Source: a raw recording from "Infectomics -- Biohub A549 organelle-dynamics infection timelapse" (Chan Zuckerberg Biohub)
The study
The archive films live A549 human lung adenocarcinoma cells carrying fluorescent organelle reporters, with or without flavivirus infection, on a combined label-free and light-sheet microscope. With this marker it holds uninfected (A1) and Zika virus, MOI 5 (A2) wells, six fields each.

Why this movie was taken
It is one uninfected control field, with no virus or vehicle added; it was not chosen for any event and may be uneventful. Top panel: green = SEC61B (endoplasmic reticulum), magenta = mCherry viral infection sensor. From general knowledge, not the record, such sensors are anchored in the endoplasmic reticulum and enter the nucleus once cut by viral protease. Bottom panel: label-free phase of the same field, one plane. 66 frames, 30 min apart, from 3.5 to 36 h after the other wells were infected (taking the archive's time as the first frame); 0.186 µm per pixel. Four frames are empty and black. Fluorescence is a projection that may not span the cells' depth, at fixed contrast with gamma 0.7; bright parts can saturate. Bleaching, drift and focus are uncorrected. Fields of a well may overlap.

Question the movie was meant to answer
Without virus, how do the cells, their endoplasmic reticulum and the sensor signal look and behave over this period?

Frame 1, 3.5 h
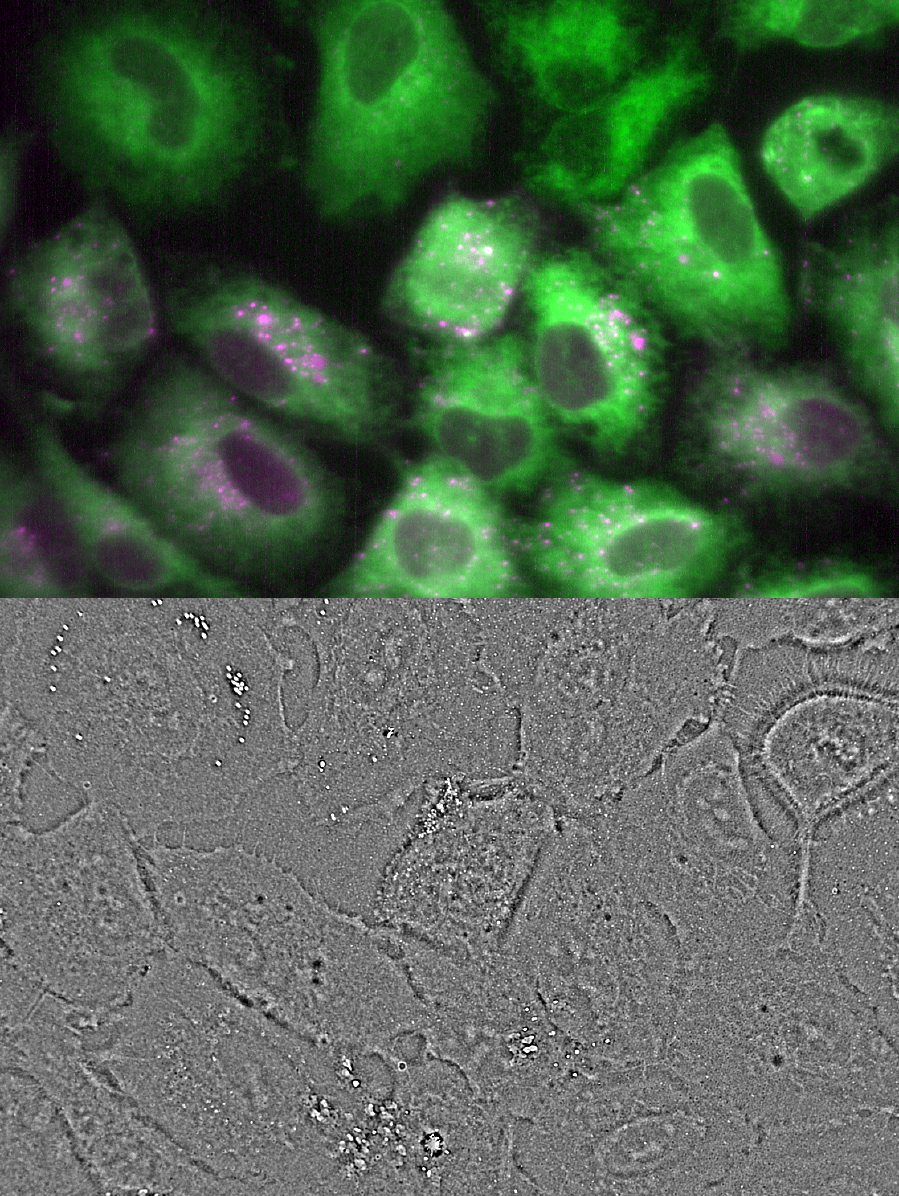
These A549 cells, a lung adenocarcinoma line resembling alveolar epithelium, are spread in a loose, subconfluent sheet and look mostly healthy in interphase. SEC61B belongs to the translocon, the channel that passes new proteins into the endoplasmic reticulum (ER). Its signal is densest around the nuclei, rims several of them where the ER continues as the nuclear envelope, and thins toward the spread margins. Brightness differs severalfold between neighbours, probably from uneven reporter expression as well as cell thickness.

The mCherry sensor should stay on ER membranes until flavivirus protease frees it to enter the nucleus. Flaviviruses also remodel the ER into replication sites, so this well sets the baseline for both readouts. Here bright cytoplasmic puncta, often clustered beside the nucleus, stand out, but they hold only about a tenth of the sensor signal; most is a weaker diffuse cytoplasmic signal, as sensor held on the ER would give. The puncta are probably lysosomes holding acid-resistant mCherry from sensor turnover, though aggregates are possible. A few dimmer-ER cells show a faint nuclear haze of sensor; without virus, this must be background, such as leak, spontaneous cleavage or out-of-focus light, so weak nuclear signal alone cannot indicate infection.

In phase, one cell near the edge has drawn in its margin, leaving a fringe of retraction fibres and a long tail still attached. It could be rounding for division, migrating or detaching; one frame cannot tell.

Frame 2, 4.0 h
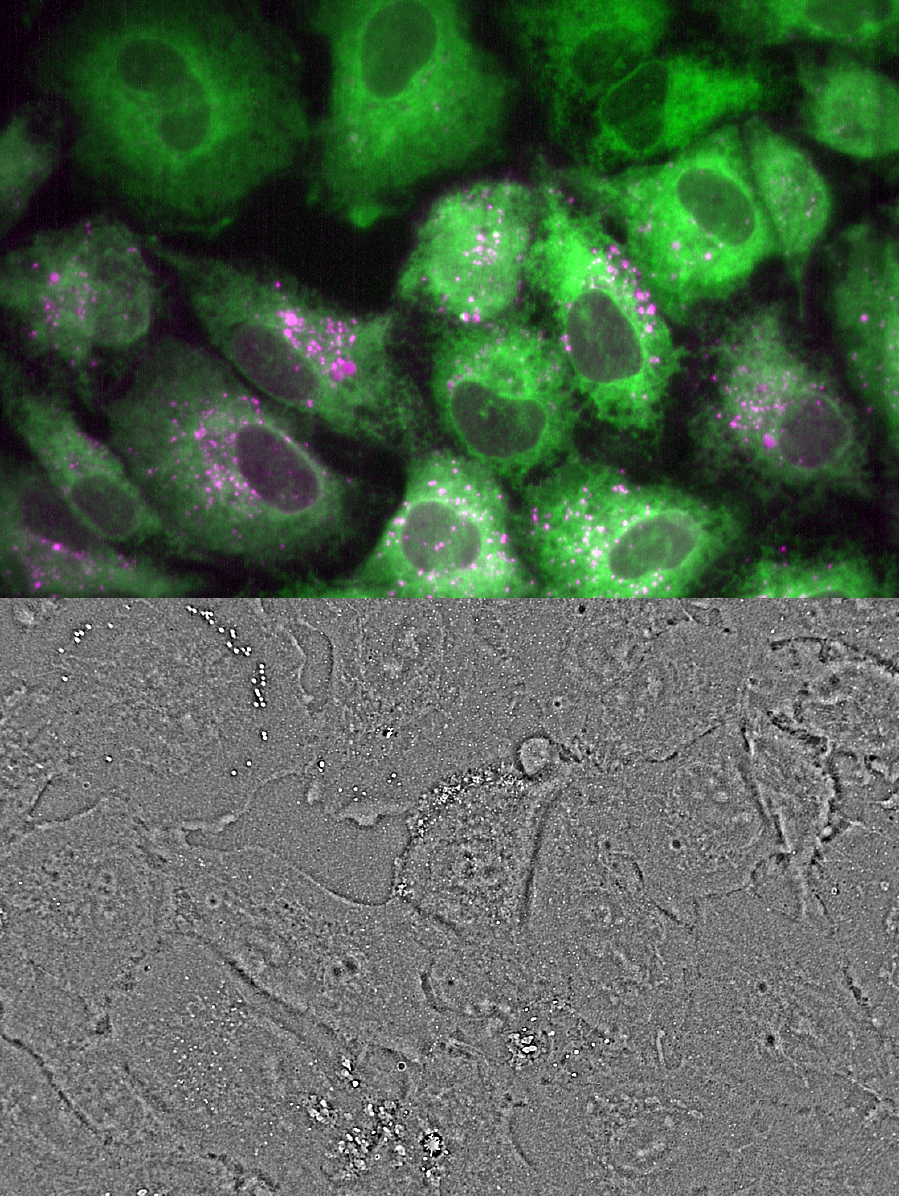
The drawn-in cell near the edge was in mitosis and has now divided, settling the question left open at 3.5 h. Two smaller cells of similar ER brightness lie where it was, flattened and with ruffled margins as they re-spread; one keeps the long tail. In hindsight, the dark, irregular gap in its SEC61B signal with no clear envelope was probably the chromosome and spindle region, from which mitotic cells largely exclude ER. The retraction fibres would have held it to the substrate and guided re-spreading. Anaphase and cytokinesis fell between frames. Both daughters received ER, but neither shows a clear nuclear outline yet, perhaps because they are still thick or their nuclei are still re-forming.

Elsewhere, cells shift only slightly. Peripheral ER meshwork, nuclear rims and sensor puncta look crisper across the field, which suggests better focus rather than ER remodelling or sensor build-up. Sensor keeps its cytoplasmic pattern of bright puncta over a diffuse signal, with no new nuclear accumulation.

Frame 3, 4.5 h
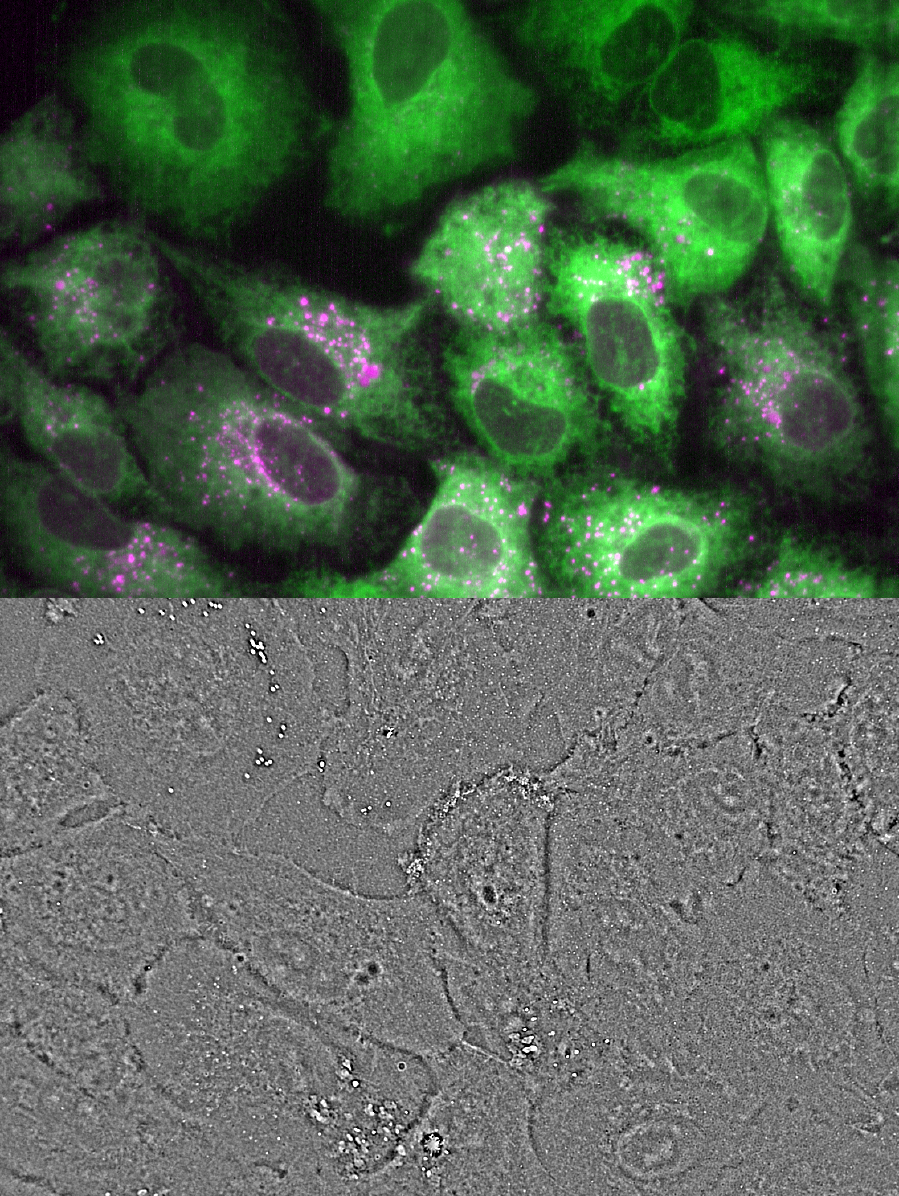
The two daughters have now rebuilt recognisable interphase ER. Each shows a dark oval nucleus bordered by SEC61B, with the ER dense around it, where at 4.0 h neither had a clear outline. Chromatin decondensation, nuclear expansion and flattening probably all contribute, and sharper focus may help. The daughter with the long tail has broadened and drawn it into a tapered end, so re-spreading is well advanced within about an hour of mitosis.

Near the centre, a bright-ER cell has withdrawn the extension above its nucleus, and its sensor puncta have regrouped at that side. Its neighbour now reaches a process past that end, an exchange of space typical of motile, subconfluent cells. The puncta move as discrete bodies, which fits lysosomes carried along microtubules, though passive displacement is possible.

The compact cell beside them still shows no clear nucleus; it is probably thick, and nothing yet establishes mitosis. The sensor shows no new nuclear accumulation. Much of the cells' shared small shift is probably drift.

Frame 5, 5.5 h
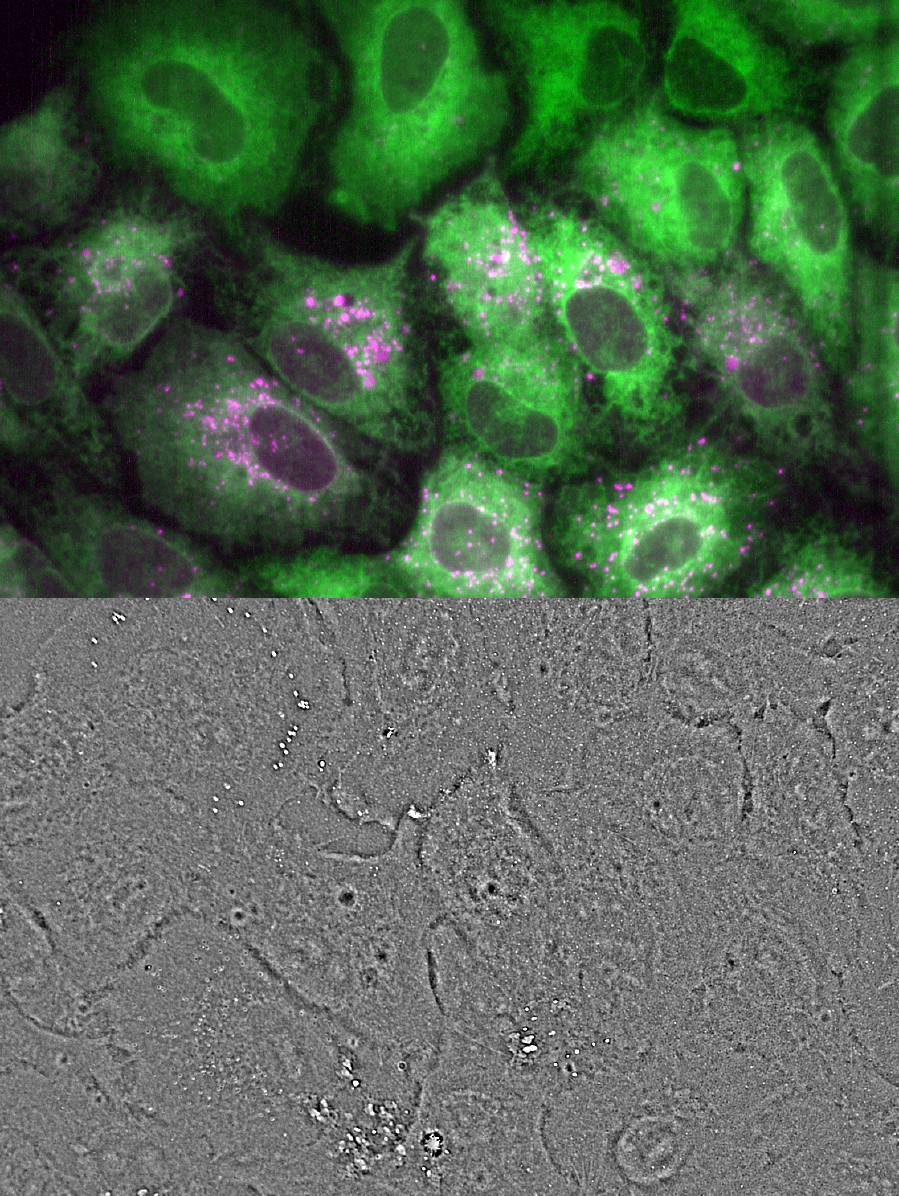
The sheet keeps rearranging by crawling, and the exchange of space near the centre has reversed. The neighbour that had sent a process past the bright-ER cell has withdrawn it and is more compact, while the bright-ER cell has pushed its ER-filled end back up and now abuts the compact cell. Probably protrusion and contact-triggered retraction are alternating within the hour, with ER following the moving cytoplasm.

The compact cell has elongated and grown thin projections at its free end. It has neither rounded nor divided over two hours, so mitosis is now unlikely; its hidden nucleus fits thickness. Its sensor puncta have gathered centrally, consistent with inward lysosome transport.

Beside the bright-ER cell's nucleus, puncta surround small ER-poor gaps, possibly the Golgi region or enlarged endolysosomes. Elsewhere, the cell with large puncta left of centre has retracted its long trailing extension. Sensor keeps its cytoplasmic pattern, with no clear nuclear gain, so this movement does not disturb the uninfected baseline.

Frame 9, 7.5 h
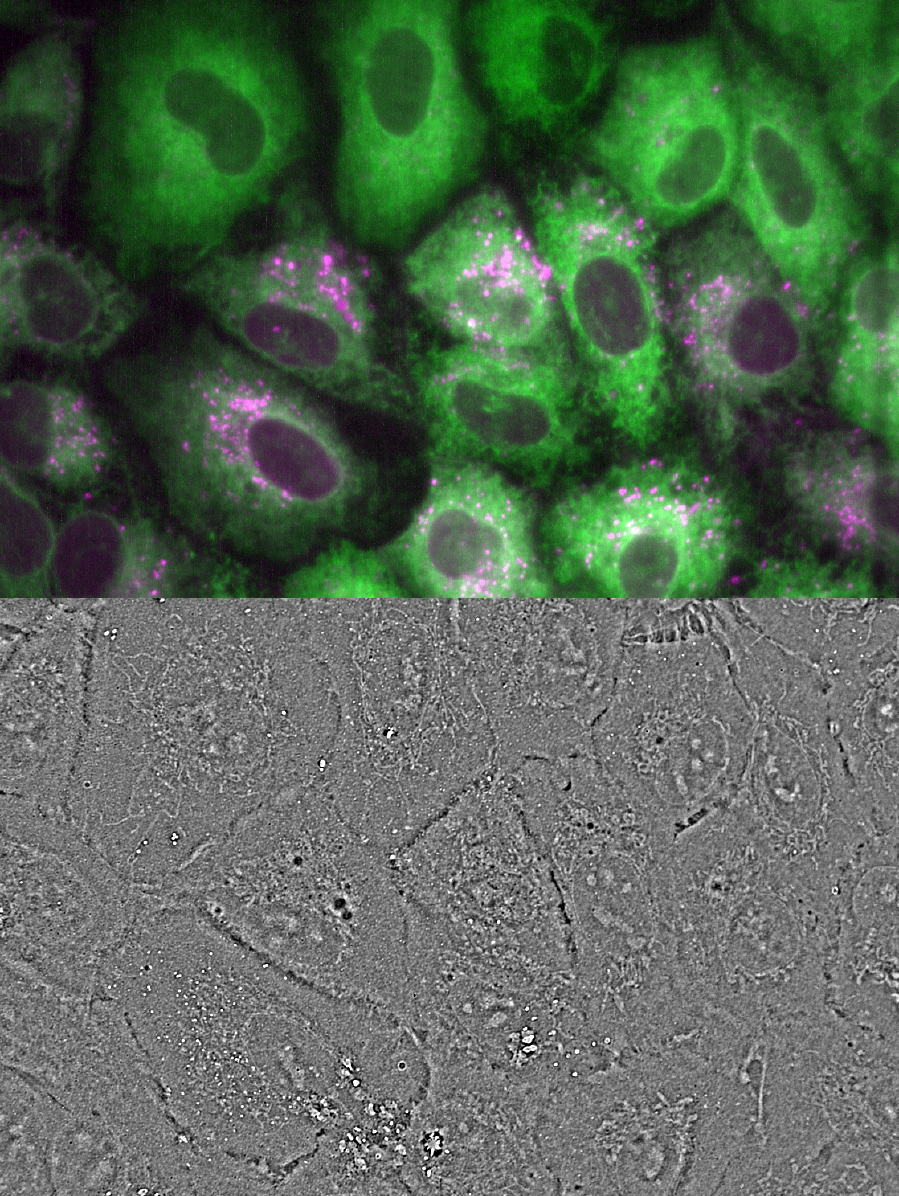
The compact central cell is now spreading instead of dividing, which supports the earlier reading that thickness hid its nucleus: the nucleus emerges from 6.0 h and now has a SEC61B-lined outline. Its pointed free end has broadened, while its sensor puncta remain clustered beside the nucleus. It and the bright-ER cell keep a straight common border, so their push-and-retract exchange has largely settled, perhaps through cell–cell adhesion.

The sheet is otherwise still mobile. One dim-ER cell on the left has crawled outward, a punctate one has entered at lower right, and the upper cells have narrowed the gap above the centre. Below the compact cell, an indented nucleus has smoothed; ER signal within its outline at 6.5–7.0 h probably marks an envelope fold.

Several dim-ER cells show a clearer nuclear sensor haze, notably the one right of the bright-ER cell, where overlying ER signal has thinned. Better focus or flattening may explain this, though slight nuclear leak is possible; without virus, it is a baseline false-positive risk.

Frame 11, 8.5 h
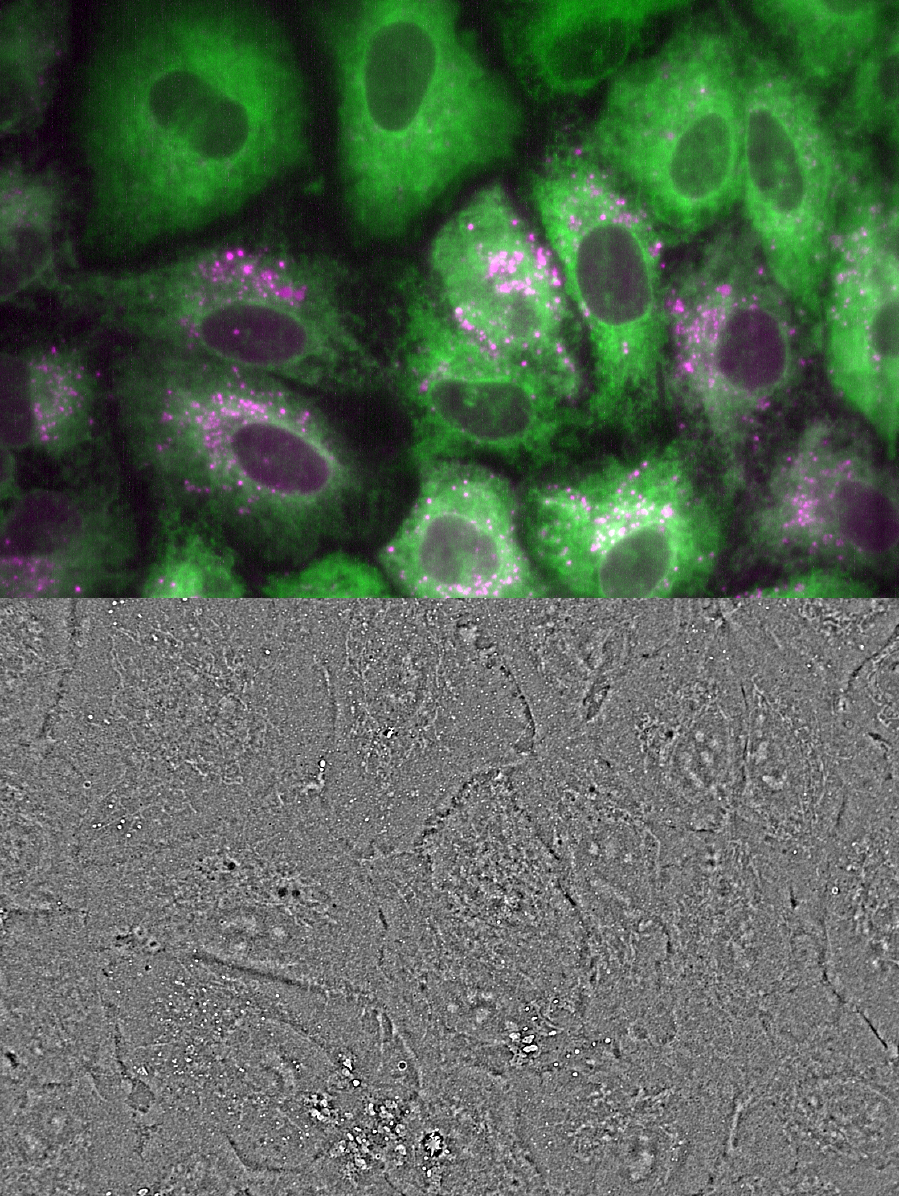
The sheet keeps crawling without settling. At top centre, a cell advances its lower margin toward the compact cell, which withdraws its side corner and lengthens, with puncta now trailing along the bright-ER border. Contact-induced retraction could link the two, but this is a guess; that border itself persists, supporting adhesion. The compact cell's nuclear outline has dimmed again, probably as thickness or overlying ER changes, so its spreading is not a steady trend.

Just below it, the nucleus that was smooth at 8.0 h is notched again, with SEC61B in the notch. This fits a reversible envelope fold, perhaps pressed in by crowding or cytoskeletal tension. The bilobed nucleus at upper left now shows a dividing line: a deep fold or two overlapping nuclei.

In the bright cell at lower right, dispersed puncta gather beside the nucleus within the last half hour, fitting inward lysosome transport. Nuclear sensor haze shows no clear rise, so the uninfected baseline holds.

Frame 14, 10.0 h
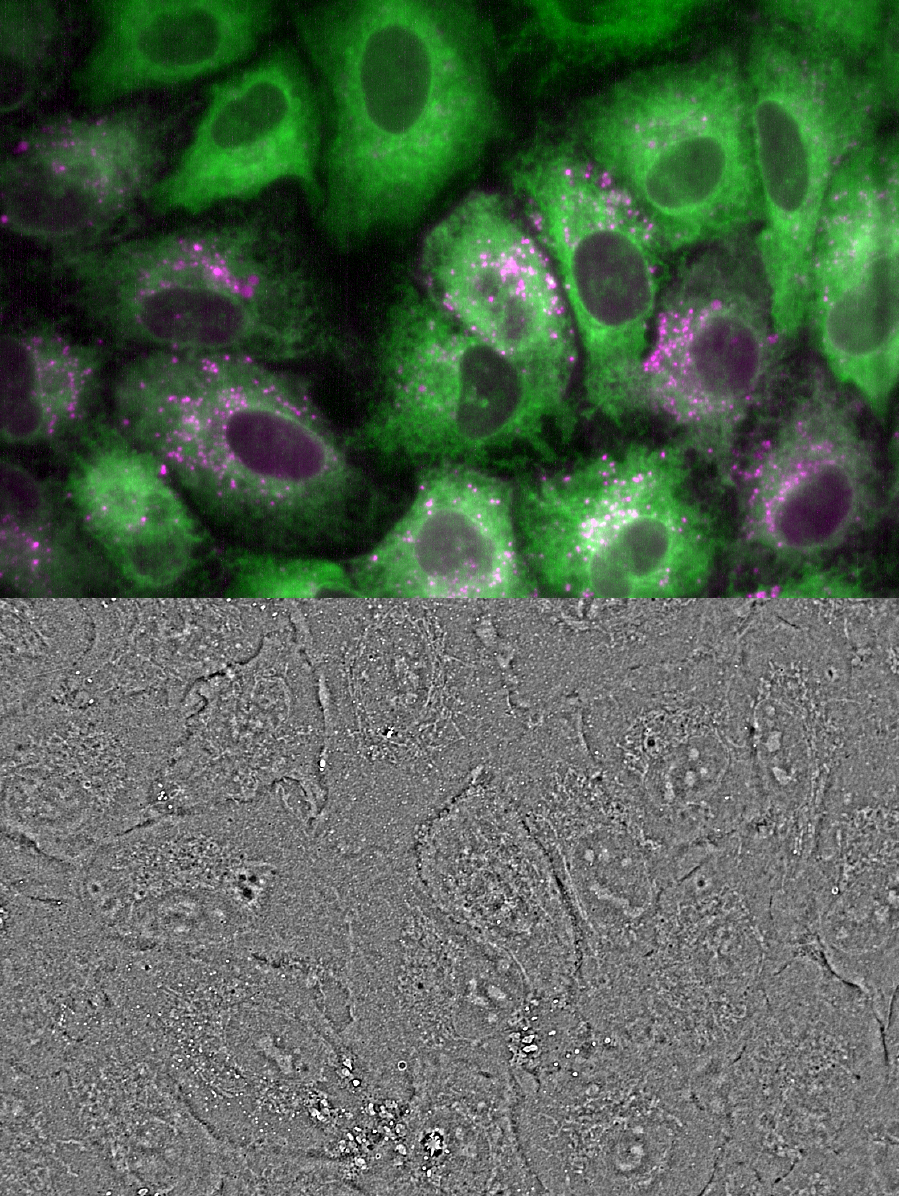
The upper-left cell has gone through mitosis, the second division seen here, and this time the rounded stage was caught. At 8.5 h its bilobed nucleus still had a clear outline. By 9.0 h the cell had rounded, retraction fibres tethering it, with SEC61B in concentric layers around a dark core, probably chromosomes and spindle after envelope breakdown. By 9.5 h two ragged, ruffling daughters had separated. By 10.0 h each has re-spread with one SEC61B-bordered nucleus, so ER and envelope recover within about an hour. The bilobed shape is still unexplained: a folded nucleus or two nuclei sharing one spindle could both give this result.

A dim-ER neighbour has crawled into the space freed by rounding. Below the compact cell, the notched nucleus has turned from crosswise to upright, keeping its internal SEC61B, so the fold probably moves with the nucleus.

The daughters show no obvious nuclear sensor, though their parent had too little for a strong test of mitotic leak.

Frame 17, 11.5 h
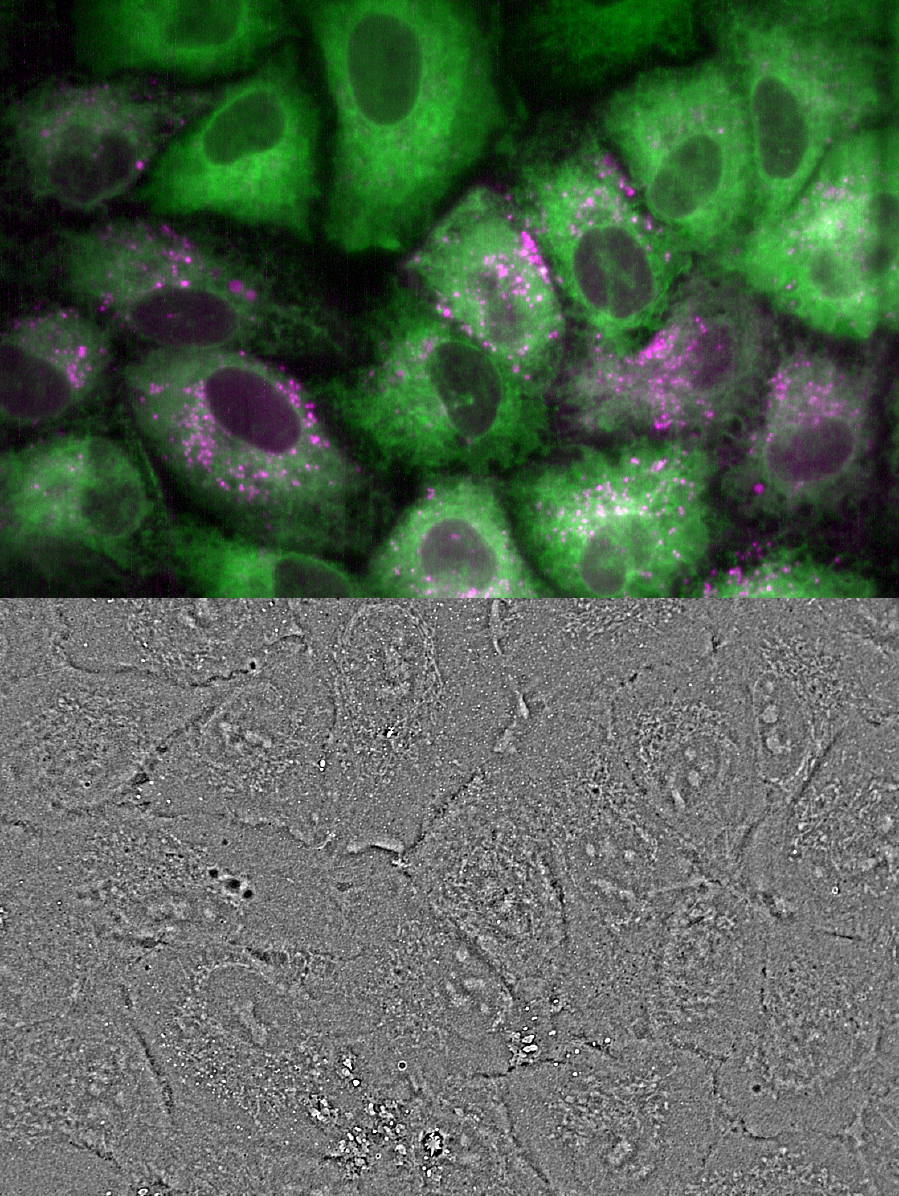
The sheet stays in interphase and keeps trading space, with no new division. The bright-ER central cell has withdrawn its lower tail, and its dim-ER, sensor-rich neighbour has extended into that ground. At upper right, a long cell has likewise shortened its tail while the cell beside it has spread inward. The lower post-mitotic daughter at upper left has broadened, its ER spreading with it.

In the sensor-rich cell left of centre, puncta now lie on both sides of the nucleus, consistent with lysosome transport or nuclear repositioning. In the cell above, the two large sensor bodies coincide with dark phase bodies, so they are distinct organelles. Since nucleoli look bright, these may be fluid-swollen endolysosomes, though focus can invert contrast.

The notched nucleus below the compact cell is smooth again but retains internal SEC61B, suggesting that envelope folds can outlast the surface notch. Nuclear sensor haze shows no sustained rise, leaving the uninfected baseline intact.

